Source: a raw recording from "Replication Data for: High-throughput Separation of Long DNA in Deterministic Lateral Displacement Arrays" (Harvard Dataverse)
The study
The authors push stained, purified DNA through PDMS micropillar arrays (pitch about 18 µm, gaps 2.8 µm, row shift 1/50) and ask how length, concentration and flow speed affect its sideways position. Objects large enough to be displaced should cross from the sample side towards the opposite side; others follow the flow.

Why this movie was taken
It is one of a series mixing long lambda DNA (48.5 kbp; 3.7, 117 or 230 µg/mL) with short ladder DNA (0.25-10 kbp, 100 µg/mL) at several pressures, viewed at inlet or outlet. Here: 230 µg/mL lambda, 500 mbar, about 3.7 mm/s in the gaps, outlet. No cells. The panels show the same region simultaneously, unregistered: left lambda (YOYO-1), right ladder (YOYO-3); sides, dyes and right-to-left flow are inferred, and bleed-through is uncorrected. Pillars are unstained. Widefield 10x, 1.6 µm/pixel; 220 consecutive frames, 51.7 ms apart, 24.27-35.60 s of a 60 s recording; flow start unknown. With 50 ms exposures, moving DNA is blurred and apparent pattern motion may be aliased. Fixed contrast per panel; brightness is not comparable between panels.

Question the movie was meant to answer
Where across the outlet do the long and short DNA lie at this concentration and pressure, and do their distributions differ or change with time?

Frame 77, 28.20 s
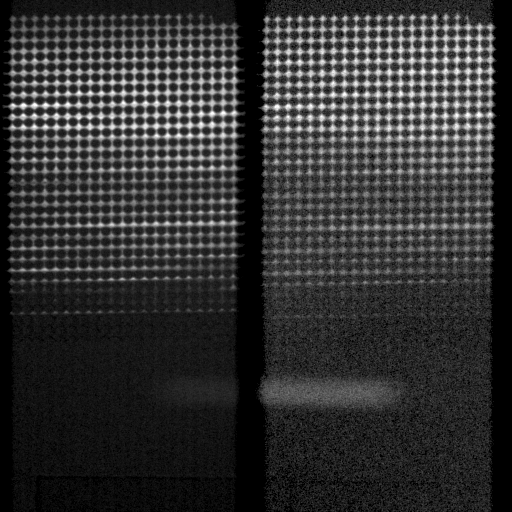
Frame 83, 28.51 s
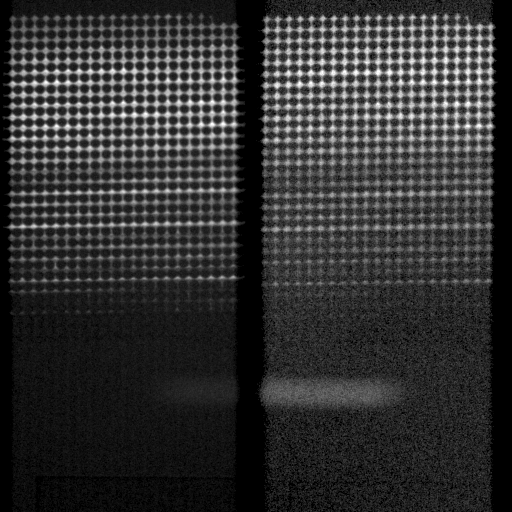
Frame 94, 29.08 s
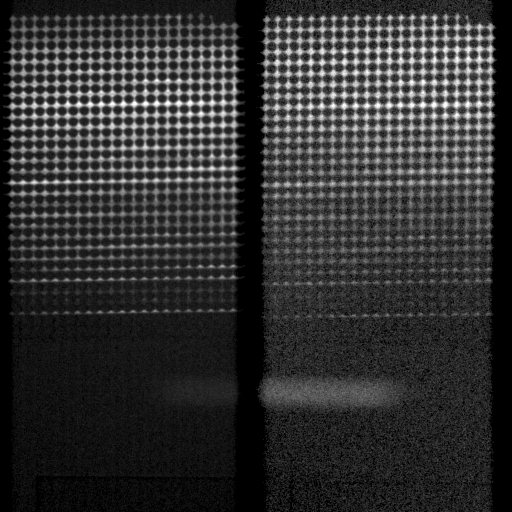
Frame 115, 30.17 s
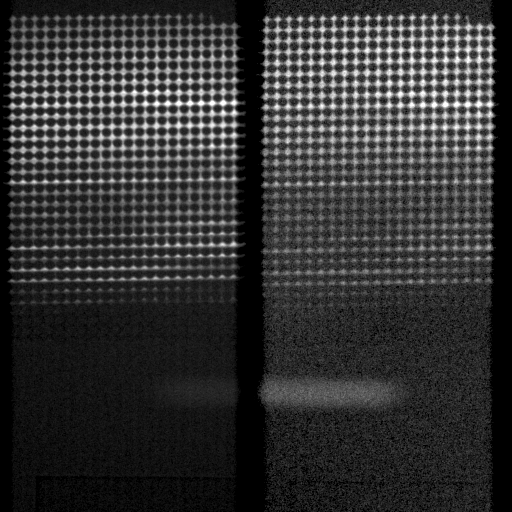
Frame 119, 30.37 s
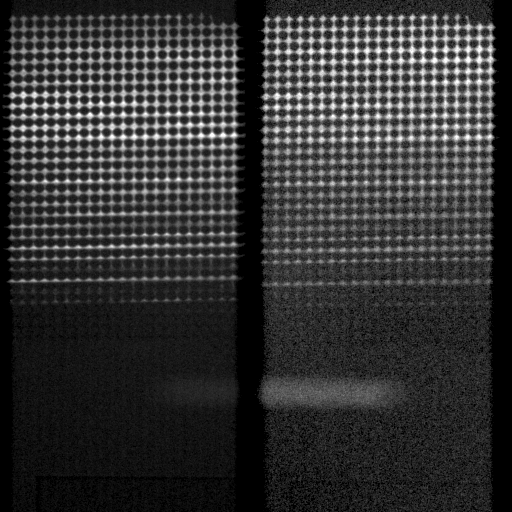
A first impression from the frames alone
Lambda lanes a few pillar rows apart switch on and off on separate schedules, and core and edge move independently. Seen: individual lanes fill and drain from the upstream end within tenths of a second, while lanes two to four rows away stay fed for many crossing times (28.25-28.51 s, 31.00-31.36 s). Core and edge move apart by 28.20 s and shift outward together at 30.79 s. A common supply pulse or a rigid sideways sway would move all rows together, so neither explains this. Known: concentrated, overlapping DNA in pillar arrays can form flow-driven elastic waves. Inference: lambda is redistributed among rows upstream by an elastic instability. Clumpy sample is not excluded by this movie alone. If correct, the lateral outlet position fluctuates around a mean, which limits sorting purity at this load.

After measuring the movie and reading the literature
Neighbouring DNA lanes fluctuate mostly out of step
In one 11-second outlet movie at 500 mbar, neighbouring lanes of concentrated DNA brighten and fade mostly out of step as DNA-rich stretches drift past; a second concentrated movie at the same pressure shows this with more coupling between neighbours, and the authors already reported this kind of unsteadiness for another DNA.

Two tests that the elastic interpretation needs, an inlet view and dilute lambda at 500 mbar, could not be run, and dilute lambda at 50 mbar counts against it: its lanes vary as much per transit (13.0%, or 7.8% detrended) as those here (12.5%, or 9.9%).

What is seen is solid. When concentrated lambda DNA leaves the array at 500 mbar, each pillar row carries its own sequence of DNA-rich and DNA-poor stretches, far above noise (27/27 rows). Row 22 drains from upstream near frame 76 while row 18 stays fed. Of 20 adjacent pairs, 16 show no correlation beyond chance; 4 are weakly positive, at most 0.31. A lag search found no shared signal in 21 adjacent pairs but did in 5 of 20 second neighbours, and would usually miss a shared fraction of 30%. The rows also sum to more variance than independent rows should. So the lanes are weakly coupled, not independent. The 117 µg/mL movie repeats the fluctuations with more coupling (10 of 19 pairs). Core and edge centroids are uncorrelated; the 'shift together' at 30.79 s is not confirmed at that frame.

The pattern is carried along lanes, not switched in the field. Core lanes are slower than outer ones in 3 of 3 semidilute movies. Unequal speeds could put a shared supply pulse out of register, so lack of synchrony alone does not exclude one. Density as the cause of slowing is unproven: lanes are not slower when brighter (11/20, 7/20), and the few usable core lanes of the dilute movie are slow too.

For elasticity: at the same concentration and equal transits, 20 of 20 rows fluctuate about twice as much at 500 as at 50 mbar, for every background and detrending choice. Passive carriage of a fixed clumpy sample does not predict that. But this is one movie against one, and the excerpt gives one 50 mbar window. Redistribution among rows is not shown: total DNA varies and no exchange was found. Mechanism: cannot tell, leaning elastic (50%) over uneven feed (35%).

The excerpt is 11 s of depth-projected widefield; blur and row averaging lower contrast, and row spill adds coupling, so neither creates out-of-step lanes.

The source paper already reports lateral instability and concentration pulsing for T4 DNA, attributes them to viscoelasticity and entanglement, and notes the limit on separation. Related arrays from the group show lambda waves. What remains is the row-by-row timing in lambda at this outlet: a new case of a known kind.

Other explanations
1. Uneven or bunched feed carried passively, 35%. For: advection; total varies; dilute movies also fluctuate; the group ascribes stripes in its related arrays most likely to sample concentration fluctuations plus inlet focusing. Against: twofold stronger at 500 than 50 mbar, 20/20 rows but one movie each.
2. Shared supply pulse put out of register by unequal lane speeds, about 10%. The first reader's exclusion is too quick: core and outer lanes differ about 1.4-fold in speed, so a pulse could arrive seconds apart over 22.9 mm (inference). For: weak positive coupling (4/20 adjacent pairs; 5/20 second neighbours in the lag search). Against: 0/21 adjacent pairs in the lag search; shared fractions of 30% or less would be missed.
3. Rigid sway: 6% of high-passed variance (11% at 117 µg/mL). Rejected as main cause.
4. Lamp, noise, repeated frames, saturation: rejected.
5. Imaging: single-plane widefield projection through depth and spill between rows could add positive neighbour correlation and mix speeds, not create out-of-step lanes; lane averaging and 50 ms exposure reduce contrast; gamma, smoothing and 8-bit export do not alter timing. The 11 s excerpt cannot show slow cycles and gives few transits at 50 mbar, so it could produce the low 50 mbar value.
6. Aliasing: unlikely, lag 2.2 frames and half-life 3-4 frames.
7. Bleed-through: panels correlate up to 1.00, so ladder behaviour cannot be separated.

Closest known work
Nearest: PMC9611613 (opened): same device and dataset, same class of instability, proposed cause and consequence for sorting; it shows T4 whole-stream undulation and concentration pulsing. Left as new: only the row-by-row timing in lambda at a DLD outlet.
PMC10893274 (opened in passages): 400 µg/mL lambda in quadratic, hexagonal and disordered arrays; device-scale waves, zig-zags, flow switching; says waves interfere with DLD sorting; warns of sample concentration fluctuations. No DLD lane-by-lane correlation in the passages read.
PMC10603618 (opened in passages): DNA waves in triangular-pillar arrays, onset De 46-230.
Not opened: Strom et al. 2023 Lab Chip (cyclic DNA patterns) and De et al. 2017 'Lane change in flows through pillared microchannels', both seen as references in PMC10893274 and either could cover this; PMC5430809 (abstract only), elastic turbulence in semidilute DNA.

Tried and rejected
Lamp flicker, repeats, saturation. Rigid sway and common gain. Zero-sum exchange between rows at 500 mbar: no adjacent pair below null, 0/20 and 0/19. At 50 mbar core and edge sums anticorrelate (r=-0.86, total CV 0.69%) but over few independent transits. Full independence: rejected in favour of weak coupling (4/20; 10/19 at 117 µg/mL). Density-dependent slowing within a lane: not found (11/20, 7/20). Ladder co-fluctuation versus bleed-through: inconclusive. Literature on density-dependent lane speed or bistable pores: nothing relevant in one search each.

